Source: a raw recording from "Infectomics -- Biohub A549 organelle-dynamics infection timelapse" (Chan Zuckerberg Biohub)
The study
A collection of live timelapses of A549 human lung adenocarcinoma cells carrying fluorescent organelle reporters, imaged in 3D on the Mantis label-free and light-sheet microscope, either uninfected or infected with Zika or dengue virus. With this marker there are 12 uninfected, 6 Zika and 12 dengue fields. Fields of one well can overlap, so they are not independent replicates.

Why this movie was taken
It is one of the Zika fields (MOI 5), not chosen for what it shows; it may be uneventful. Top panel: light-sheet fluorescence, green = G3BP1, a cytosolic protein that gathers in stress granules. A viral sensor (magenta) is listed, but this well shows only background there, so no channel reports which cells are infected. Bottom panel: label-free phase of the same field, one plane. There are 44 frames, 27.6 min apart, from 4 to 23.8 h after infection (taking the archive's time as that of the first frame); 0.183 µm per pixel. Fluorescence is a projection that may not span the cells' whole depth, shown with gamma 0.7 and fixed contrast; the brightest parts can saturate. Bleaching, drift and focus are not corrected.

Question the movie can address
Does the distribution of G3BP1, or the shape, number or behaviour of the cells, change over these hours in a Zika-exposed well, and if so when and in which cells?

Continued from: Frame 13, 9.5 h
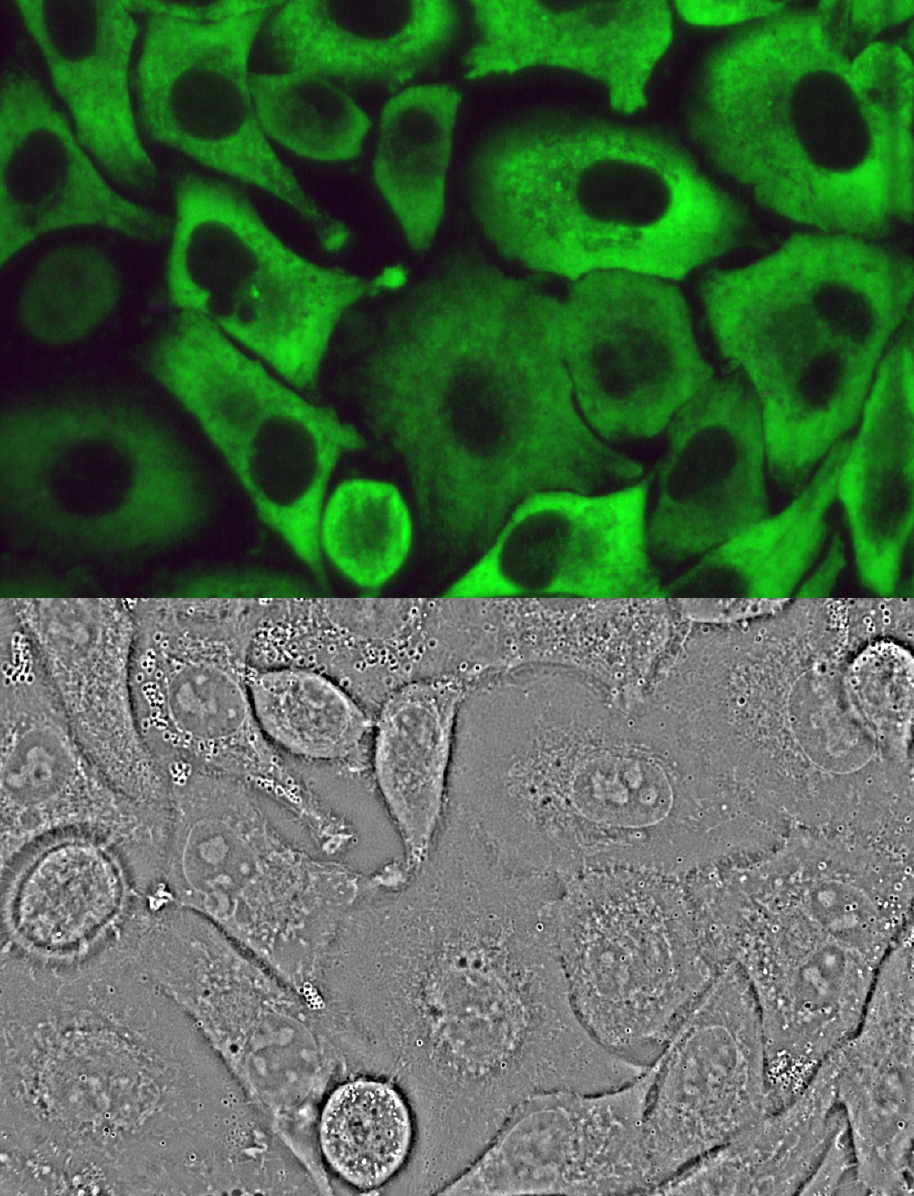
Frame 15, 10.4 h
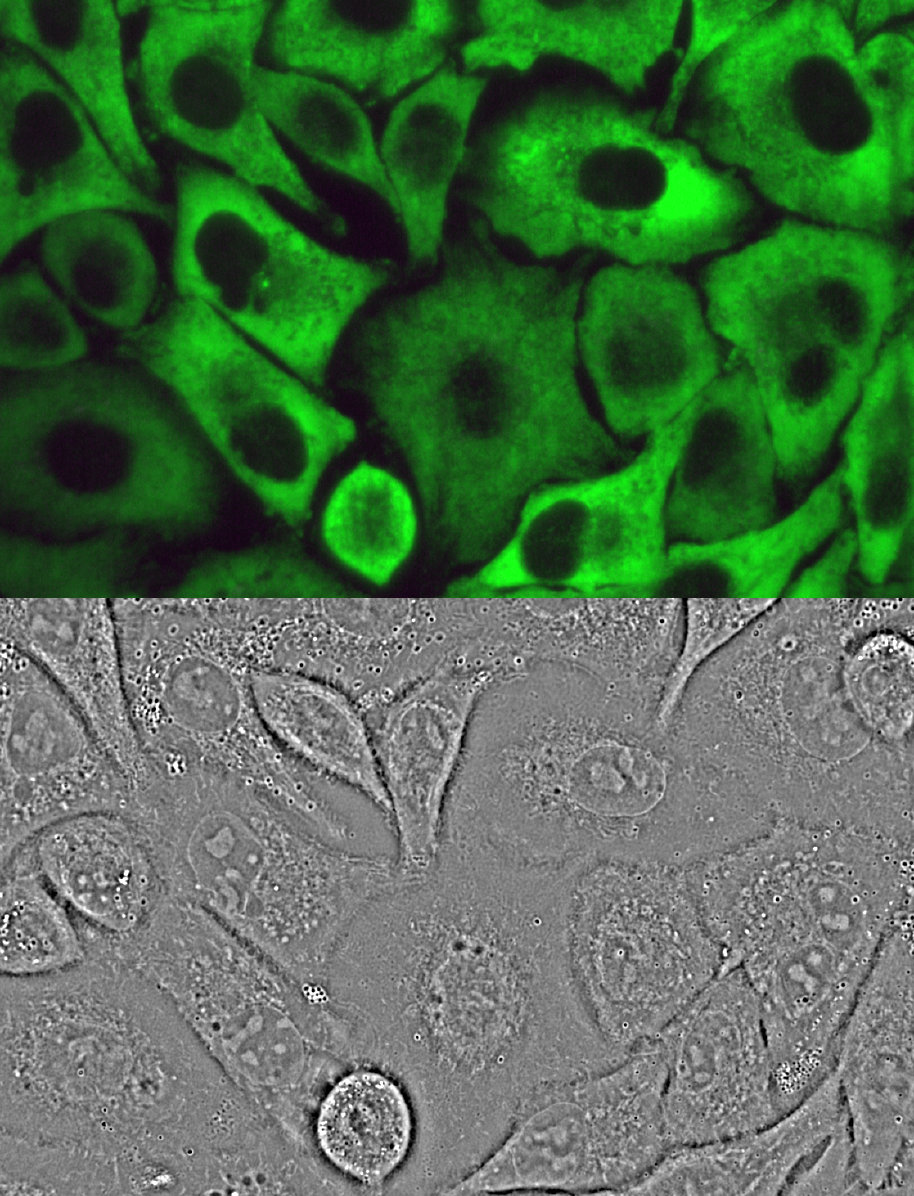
The left-margin mitotic cell finishes dividing: by 10.0 h the sphere has become two daughters, and both show G3BP1-poor nuclei again, the second division completed since 8 h to restore nuclear exclusion this quickly. By 10.4 h they are flattening side by side. The triangular cell's daughters also keep elongating across the shrinking gap.

The lone-focus cell, whose oval nucleus now lies above the large spread cell, is strongly polarised: G3BP1 has been brightest on one side of its nucleus since about 7 h and is at its most intense at 10.4 h, while that margin is scalloped. The smooth, non-granular signal suggests thick cytoplasm massed behind a retracting edge, rather than condensation into stress granules; a few perinuclear specks remain. Nearby, a cell at the upper margin sends a slender process downward, perhaps the one that rounded at 7.7 h re-attaching.

The lobed-nucleus cell withdraws its process but keeps one or two tiny foci, too few for a stress-granule response. The compact cell stays rounded and intact.

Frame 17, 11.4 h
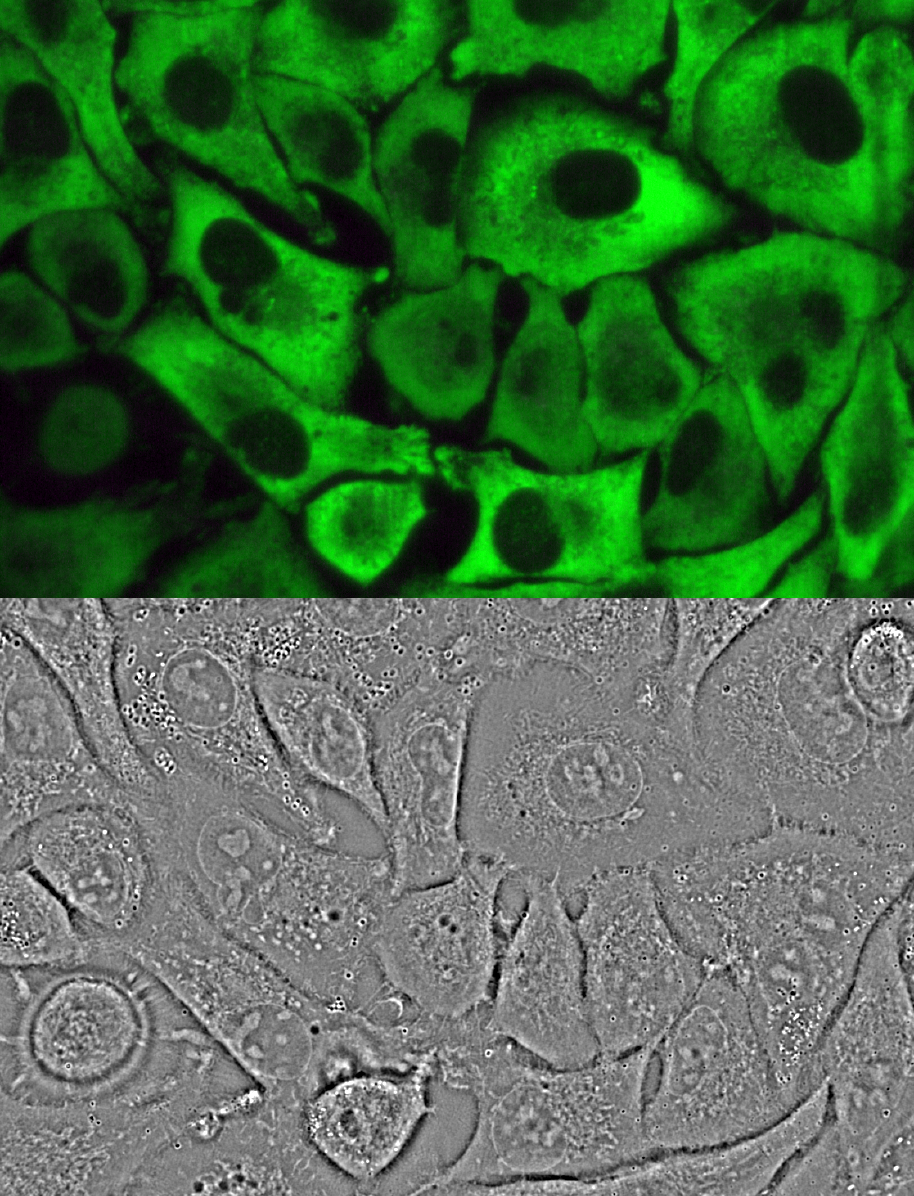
The large spread cell divides within an hour, and its neighbours begin closing the space it vacates. Its small, blurred G3BP1-poor area at 10.4 h was probably late prophase. By 10.9 h it is rounded, with long retraction fibres, G3BP1 throughout and a faint central band, probably the metaphase plate. By 11.4 h two daughters are attached, with nuclear exclusion only partly restored; the one nearer the lobed-nucleus cell apparently inherits the dark vacuoles.

Bordering cells ruffle into the opening. Small vacuoles then appear in the lobed-nucleus cell, again fitting macropinocytosis, while its G3BP1 foci fade. The dim flat cell at the left margin keeps its nucleus until 10.9 h, then rounds into mitosis by 11.4 h.

The compact cell, rounded for most of the time since 4 h, ruffles into the vacated space and becomes angular, a partial re-spreading. The bright oval-nucleus cell keeps its smooth one-sided G3BP1 accumulation and perinuclear specks, without a convincing stress-granule response.

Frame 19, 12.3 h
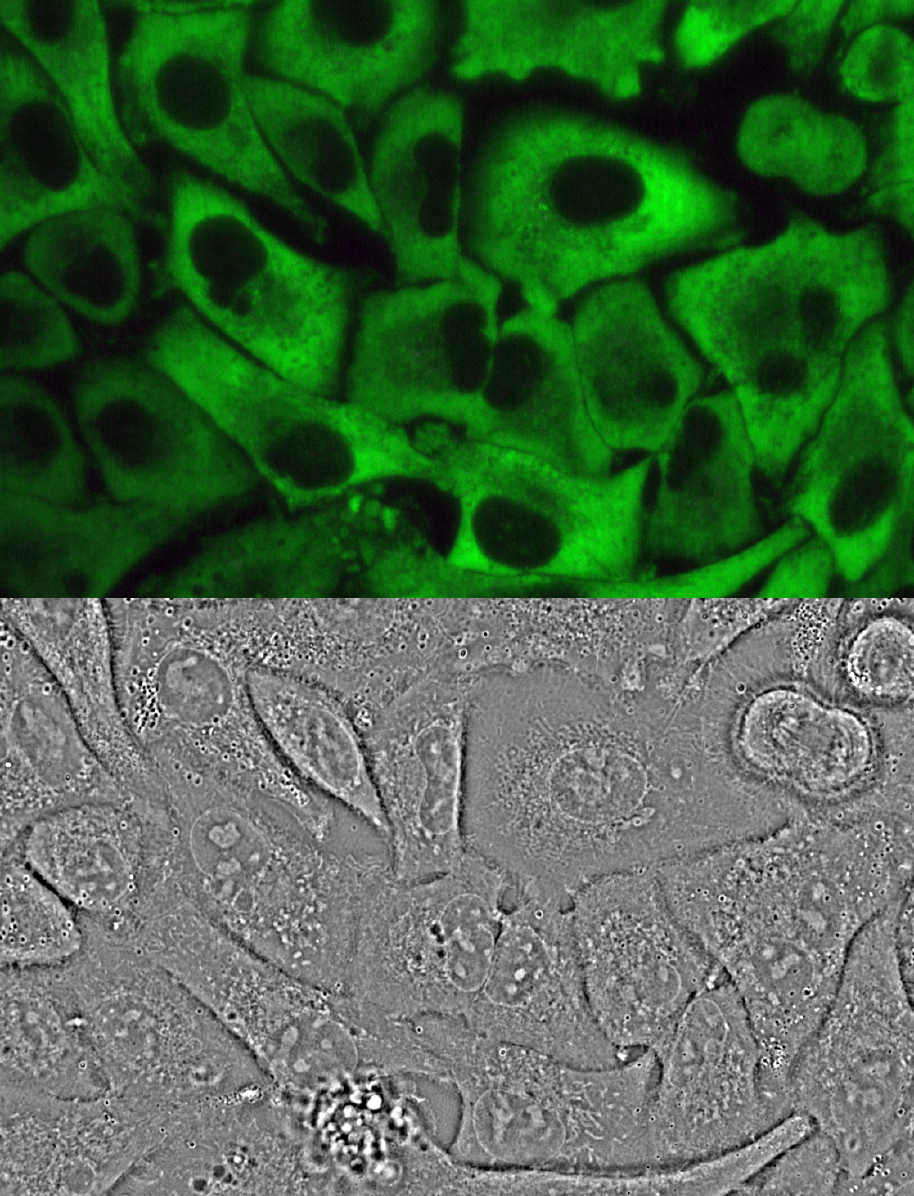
The compact cell beside the bright daughters dies, the first clear death in this field. Attached with an intact margin at 11.4 h, it swells into large G3BP1-filled blebs by 11.8 h. By 12.3 h it is a cluster of refractile bodies, most of its G3BP1 signal gone apart from a few bright remnants. Violent blebbing then fragmentation suggests apoptosis, with the signal loss probably reflecting leakage through failing membranes. The cell was already round at 4 h and only briefly re-attached, and it did not divide, so its poor attachment long preceded death. Zika or ordinary culture loss could each explain it; a second cell, near the upper right, has stayed round just as long and is still intact, so rounding alone does not predict death.

Division continues elsewhere. The left-margin mitotic cell has two flattening daughters by 11.8 h. The big cell at upper right has a dented nucleus then, probably prophase, and by 12.3 h is a furrowed pair in cytokinesis. The large spread cell's daughters regain sharp G3BP1-poor nuclei and fill the remaining gaps. The oval-nucleus cell keeps its few perinuclear specks, but its one-sided accumulation softens; no cell assembles convincing stress granules.

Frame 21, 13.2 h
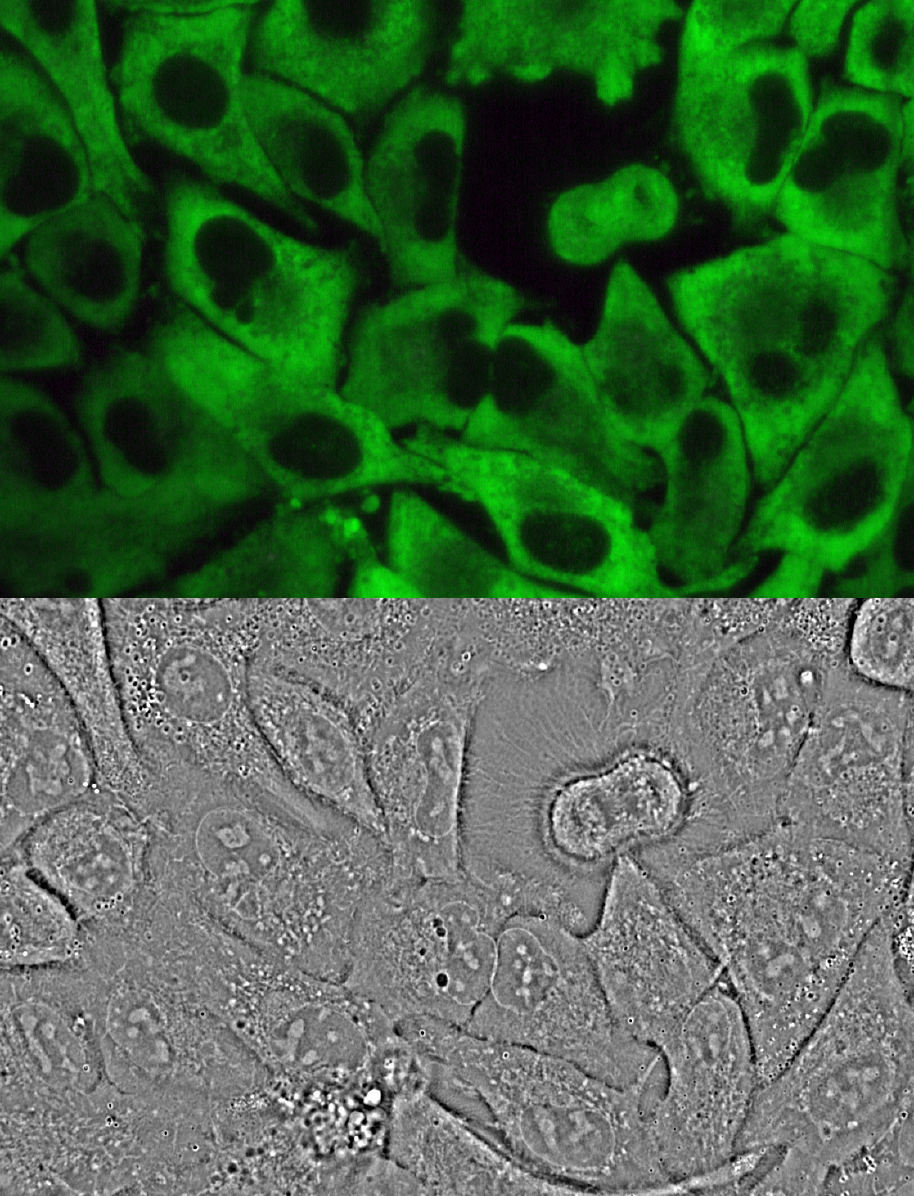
The bright oval-nucleus cell passes from an intact nucleus to cytokinesis in under an hour, so the cell I had followed for possible stress can still divide. At 12.7 h it is still flat, but its nuclear outline has gone in phase and G3BP1 has entered the former nuclear area, marking envelope breakdown before rounding. By 13.2 h it is a furrowed pair surrounded by retraction fibres, with small G3BP1-poor areas that are probably chromosome masses. Its perinuclear specks are no longer distinct. If they were small granules, they may have dissolved, but rounding could also hide them.

The neighbour below extends a pointed process into the vacated space, by crawling or by being pulled through a remaining contact. The upper-right daughters have already spread and restored nuclear exclusion by 12.7 h. Beside the dead cell's persistent remains, a bright cell broadens into the gap. No stress-granule response or second death is evident, and infection remains unresolved.

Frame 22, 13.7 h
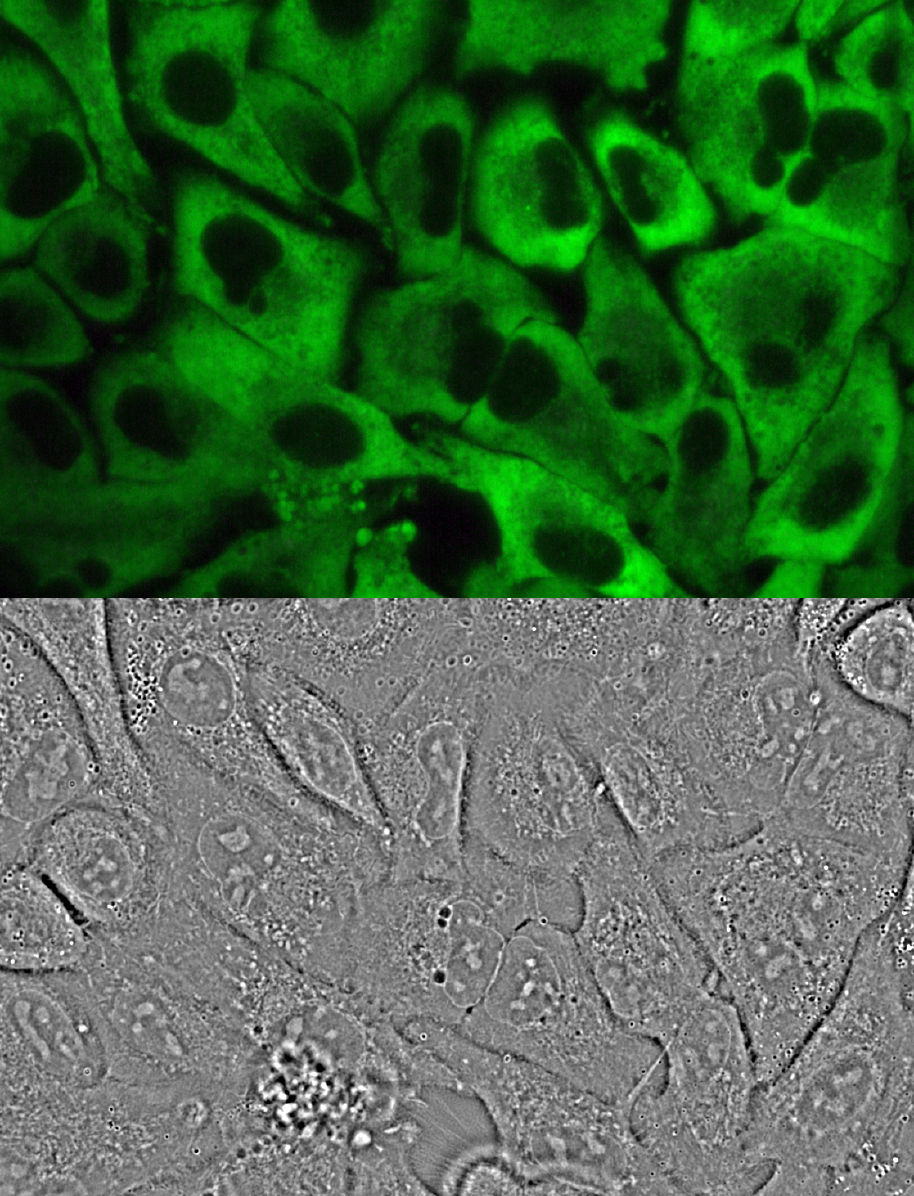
The oval-nucleus cell completes division, and its daughters rapidly re-spread to fill most of the space it vacated when rounding. The furrowed pair of 13.2 h is now two separate, attached cells with G3BP1-poor nuclei, so nuclear exclusion has again returned within one frame. Both look brighter than their neighbours, probably because they are still thick. One or two tiny specks lie beside the nucleus in the left daughter; these may be reformed or inherited foci, but are too few for a stress-granule response.

The bright cell beside the dead cell's remains reverses its earlier spreading and retracts toward the lower margin, exposing substrate crossed by fine retraction fibres. Its curved edge suggests mitotic rounding, though contraction is possible because its body is mostly out of view.

The upper-right daughters' nuclei have become more constricted, each with a large and a small lobe facing its sister. This may reflect uneven nuclear reassembly after mitosis and does not identify infection.

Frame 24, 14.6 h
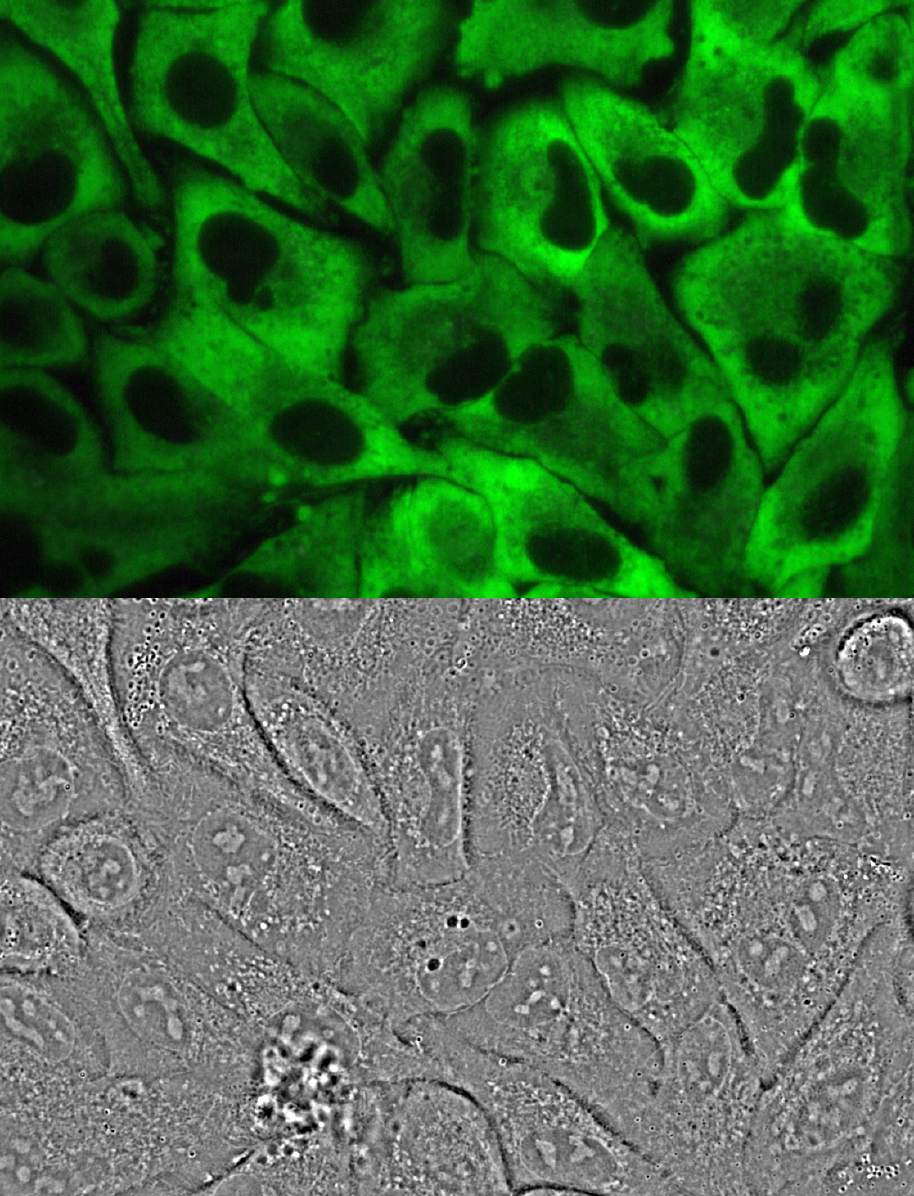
The bright cell at the lower margin comes back over the substrate it had exposed, and its smooth, curved front covers most of the retraction fibres by 14.1 h. Its round nucleus excludes G3BP1 only weakly, as in the earlier newborn cells, so this is probably a daughter re-spreading after mitosis. The division itself was out of view, and cytoplasm over the nucleus would look similar.

The oval-nucleus cell's daughters keep spreading until they touch. The left one's nucleus has become a crescent around an organelle-rich zone, probably centrosome and Golgi, and its specks are no longer distinct. The upper-right daughters' nuclear lobes merge into elongated, gently constricted nuclei, so the sharp constrictions I noted at 13.7 h were transient. Beside them, the refractile cell that has been round since 4 h draws in the pointed attachment it had at 14.1 h. Its nucleus still excludes G3BP1, so it is loosely attached rather than mitotic.

The dead cell's bodies remain refractile but lose nearly all G3BP1 signal, probably by leakage or degradation. No cell forms convincing stress granules.

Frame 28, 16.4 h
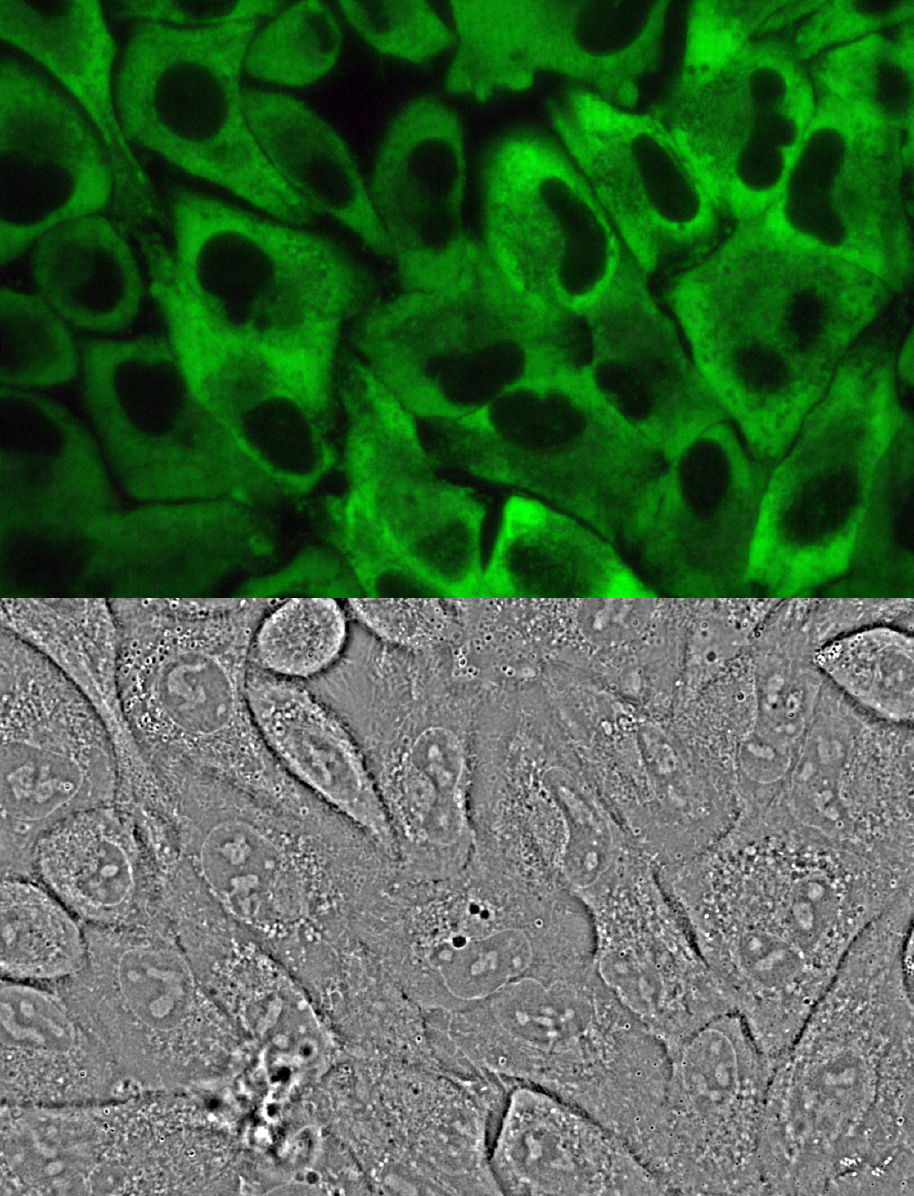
Another division at the upper margin shows that cells are still cycling at 16 h. The broad cell there rounds up with radiating retraction fibres by 16.0 h, and by 16.4 h two daughters with restored G3BP1-poor areas sit beside the substrate it vacated. The loosely attached round cell at upper right regains a pointed attachment by 15.5 h and keeps it to 16.4 h, its nuclear area G3BP1-poor throughout, so it alternates between holding on and letting go without dividing.

Beside the dead cell's remains, a cell withdraws its long bright process, leaving fine fibres by 16.0 h. The lower-margin cell pushes a pointed process into that opening, so one cell's retraction lets its neighbour advance.

Round G3BP1-bright bodies reappear among the remains at 15.5–16.0 h, then fade. Earlier dimming was therefore at least partly bodies leaving the imaged depth, not only leakage. The left oval-nucleus daughter's nucleus rounds, then becomes kidney-shaped again, probably under cytoskeletal forces. No convincing stress granules form.

